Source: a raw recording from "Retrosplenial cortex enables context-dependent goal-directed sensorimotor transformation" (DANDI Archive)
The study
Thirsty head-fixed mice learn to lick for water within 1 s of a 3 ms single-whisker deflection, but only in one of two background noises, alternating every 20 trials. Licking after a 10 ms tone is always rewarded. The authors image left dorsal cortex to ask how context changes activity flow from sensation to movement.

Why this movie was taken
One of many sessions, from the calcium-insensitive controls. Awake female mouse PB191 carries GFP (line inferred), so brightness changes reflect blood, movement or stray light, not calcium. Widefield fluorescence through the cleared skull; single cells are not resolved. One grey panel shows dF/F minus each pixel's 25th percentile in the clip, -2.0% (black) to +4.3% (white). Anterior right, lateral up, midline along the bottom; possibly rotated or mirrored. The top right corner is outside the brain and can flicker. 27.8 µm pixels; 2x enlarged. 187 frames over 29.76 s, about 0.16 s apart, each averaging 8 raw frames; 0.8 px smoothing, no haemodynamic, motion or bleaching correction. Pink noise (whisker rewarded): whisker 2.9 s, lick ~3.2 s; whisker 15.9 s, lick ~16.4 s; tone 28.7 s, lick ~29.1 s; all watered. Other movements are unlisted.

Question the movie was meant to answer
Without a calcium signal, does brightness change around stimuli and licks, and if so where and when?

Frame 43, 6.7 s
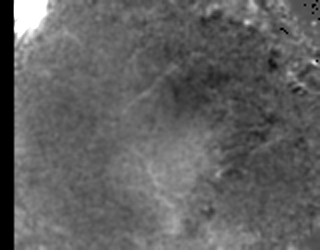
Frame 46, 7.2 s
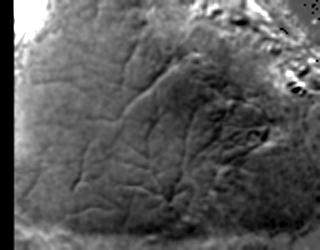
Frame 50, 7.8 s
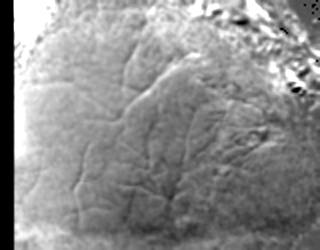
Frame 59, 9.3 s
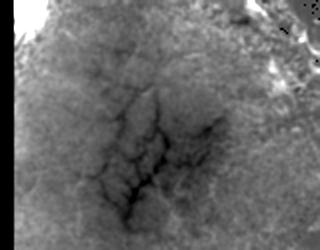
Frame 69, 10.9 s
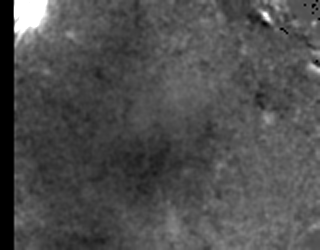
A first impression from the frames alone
Two kinds of movement may dilate two different cortical territories. Seen: both clear brain-shift episodes, when pial vessels gain paired edges and the posterolateral corner stays bright, are followed about 1 s later by strong darkening of the medial looped tree (clear at 8.6-9.8 s and from 12.6 s). Both whisker-trial licks, when the corner goes dark, are followed 1-2.5 s later by anterolateral darkening (4.0-5.8 s and 17.8-18.9 s). The medial tree darkens only weakly after the first lick and not clearly after the second. Inference: body or limb movement may fill medial trunk/limb sensorimotor cortex, while licking fills orofacial cortex, so the GFP signal would carry a map of motor acts without calcium. This is more specific than general arousal and would matter for correcting lick-aligned calcium maps. Against a clean split: the 13 s event also covers anterolateral cortex, and smaller shifts near 23.8 and 25.4 s are not followed by a dark tree. There are only two examples of each kind.

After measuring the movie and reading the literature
Licks and brain-shift movements dim different cortical patches
In two recordings of one mouse whose brain glow cannot report nerve activity, an outer front patch of cortex dimmed relative to a central patch 1 to 2 seconds after all 5 licks tested, and the reverse held after all 4 unlabelled movements that shifted the brain, though some events dimmed both patches and one of two other mice did not show the split.

What cannot be said comes first. No body video, blood-volume channel or per-mouse atlas was available, so "limb movement", "limb cortex" and "dilation" are inferences, and the split is shown in one mouse only.

What is seen: in PB191, across two recordings, anterolateral cortex is dim relative to medial cortex 1.0-1.6 s after 5 of 5 licks, and medial cortex is dim relative to anterolateral after 4 of 4 brain shifts. The main movie supplies two of each; the held-out movie rec_16214172, aligned to 0.3 px, supplies three licks and two shifts. Main's shift template recognises the held-out shifts and runs the opposite way around licks there, though not in main. Three of four shift maps correlate at 0.89-0.96, centred near 48% across and 73% down; lick dimming centres near 65% across and 31-55% down, close to the tongue/jaw label.

The split is not clean. The second main shift dims both territories, the held-out 13.0 s lick also dims both, and by 2.5-3 s three of five licks have turned medial. The looped arterial-looking tree named by the first reader is not selective: it darkens after licks too, in both movies. In the main clip alone the motion versus regional-balance correlation is not significant (p=0.12); in the held-out clip it is (p<0.007). Medial dimming begins 1-1.5 s after shift onset, during the movement.

Pure motion is unlikely, since single-edged dark vessels outlast displacement. Frame averaging cannot make a second-scale regional swing; the clip-mean subtraction I used can exaggerate anti-correlation within a clip, although main licks against held-out shifts still give -0.50 to -0.76. A fixed anterolateral-to-medial sequence after licking remains a real rival, because both held-out shifts follow licks closely; the second main lick, with neither shift nor clear medial dimming, argues against it.

Other mice do not establish generality. PB194 shows medial-weighted dimming after two of three bouts and both territories after the third. PB192 dims both after licks and nothing after two bouts. Their regions were not individually mapped.

The nearest known result is locomotion-evoked arterial dilation selective for forelimb/hindlimb cortex, under local neural control (PMC7556878). Behaviour-dependent, regionally varying GFP occlusion is also established (PMC12119086). The passages searched in the source paper report only absence of sensory-evoked patterns in GFP controls. What remains new is the single-trial contrast of licks and brain shifts in one GFP mouse, not found in ten searches: a new case of a known kind. Video-classified movements across all GFP sessions would settle it.

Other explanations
1. A fixed anterolateral-to-medial vascular sequence after licking, with the shift coincident (about 20%). For: both other5 shifts begin 1-2.6 s after licks, and ME-AL drifts from positive to negative. Against: the second main lick (16.4 s) has no shift and no clear medial darkening; the second main shift starts 8 s after the first lick.
2. Direct motion or illumination artefact as the full cause (about 5%). For: darkening starts during displacement. Against: single dark vessels without paired edges persist in main frames 60-66 and other5 frames 194-196 when motion is near zero. It does contaminate brightness during shifts.
3. Arousal-scaled global response whose spread varies with amplitude (about 10%). For: PB194 at 16.5 s dims AL -1.89 and ME -1.85; PB192 licks dim both. Against: in PB191's pure shift events AL is at or above the clip mean while ME is dark.
4. Venous or pressure change. The fan-shaped midline tree brightens around licks, possibly venous emptying; it coexists with the dark tree in frames 32-37 and does not explain the medial dimming.
5. Processing or excerpting. Averaging (8 or 15 raw frames) and 0.8 px smoothing cannot create a second-scale regional swing. The 25th-percentile subtraction is a fixed offset per pixel, so it moves the zero of ME-AL but not its change. My subtraction of the clip mean pushes maps within one short clip toward anti-correlation; across files, main licks versus the other5 shifts are still -0.50 to -0.76, but other5 licks versus the first main shift are only -0.43 to +0.25. Clips are excerpts chosen from long sessions, so frequency is unknown.
6. Chance with nine non-independent events and a lick window chosen with data in view.

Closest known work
NEAREST: PMC7556878 (opened by passage; Echagarruga et al. 2020). Locomotion dilates arteries in forelimb/hindlimb S1 (onset 0.59 +/- 0.31 s); it cites Gao et al. 2015 that they dilate significantly more than arteries just outside; locomotion-evoked dilation blocked by muscimol. Same: movement-selective, somatotopic arterial dilation on a similar time scale. Differs: locomotion only; no licking contrast; no single-trial GFP map of two acts.
LEFT AS NEW: only the side-by-side contrast of lick and brain-shift events in single GFP trials, in one mouse.
PMC12119086 (opened by passage): GFP in widefield and two-photon imaging shows regionally heterogeneous, behaviour-dependent haemodynamic occlusion; names chewing and licking as strong drivers of brain movement. Differs: visuomotor/locomotion in V1 and ACC.
PMC11209646 (opened by passage): haemodynamic maps relate to arousal and orofacial movement and vary by region; no separate effectors.
PMC11931294 (opened by passage): locomotion causes an early HbT fall in midline draining veins before the arterial rise; resembles the bright fan here; no licking.
PMC7332290 (opened by passage): lick bouts come with oral-facial, hindlimb and whisker movement in GCaMP mice; supports mixed events; calcium, not vascular.
PMC9010417 (opening only, not opened): locomotion and sensory-evoked haemodynamics.

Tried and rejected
Corner brightness as shift marker: rejected, bright by default.
Looped tree as selective marker: rejected; darkens after licks as well, and motion-to-tree in other5 is not significant (r=0.40, p=0.14).
Main full-clip motion versus ME-AL p=0.12, ME p=0.35, AL p=0.82: not significant; other5 AL p=0.056.
Late lick windows: ME-AL at +2.0 s 1.88, 1.09, 0.43, -0.30, 0.65; at +3 s 1.34, 0.54, -0.03, -1.47, -0.88.
PB192 (other3): licks dim both (AL/ME -1.44/-0.88, -1.61/-1.43, -1.24/-0.49); motion bouts near 9 and 13 s, without listed licks, give no dimming (+0.21/+0.12, +0.26/-0.03).
PB194 (other2): bouts at 6.3 s (-0.55/-1.46) and 10.0 s (+0.16/-0.75) medial-weighted; 16.5 s both (-1.89/-1.85); its licks are weak or variable (-0.29/-0.47, -0.08/+0.12, -0.64/+0.21). Regions were not remapped in these mice and bouts were found by frame change, not displacement direction.
other5 near 21 s: both regions dim after a brief lick-like corner darkening at 19.5 s; a counterexample if that was licking.
First reader's smaller shifts near 23.8 and 25.4 s: scores stay at or below about 0.05 and ME-AL stays near zero; no dark tree follows, so small displacement is not enough.

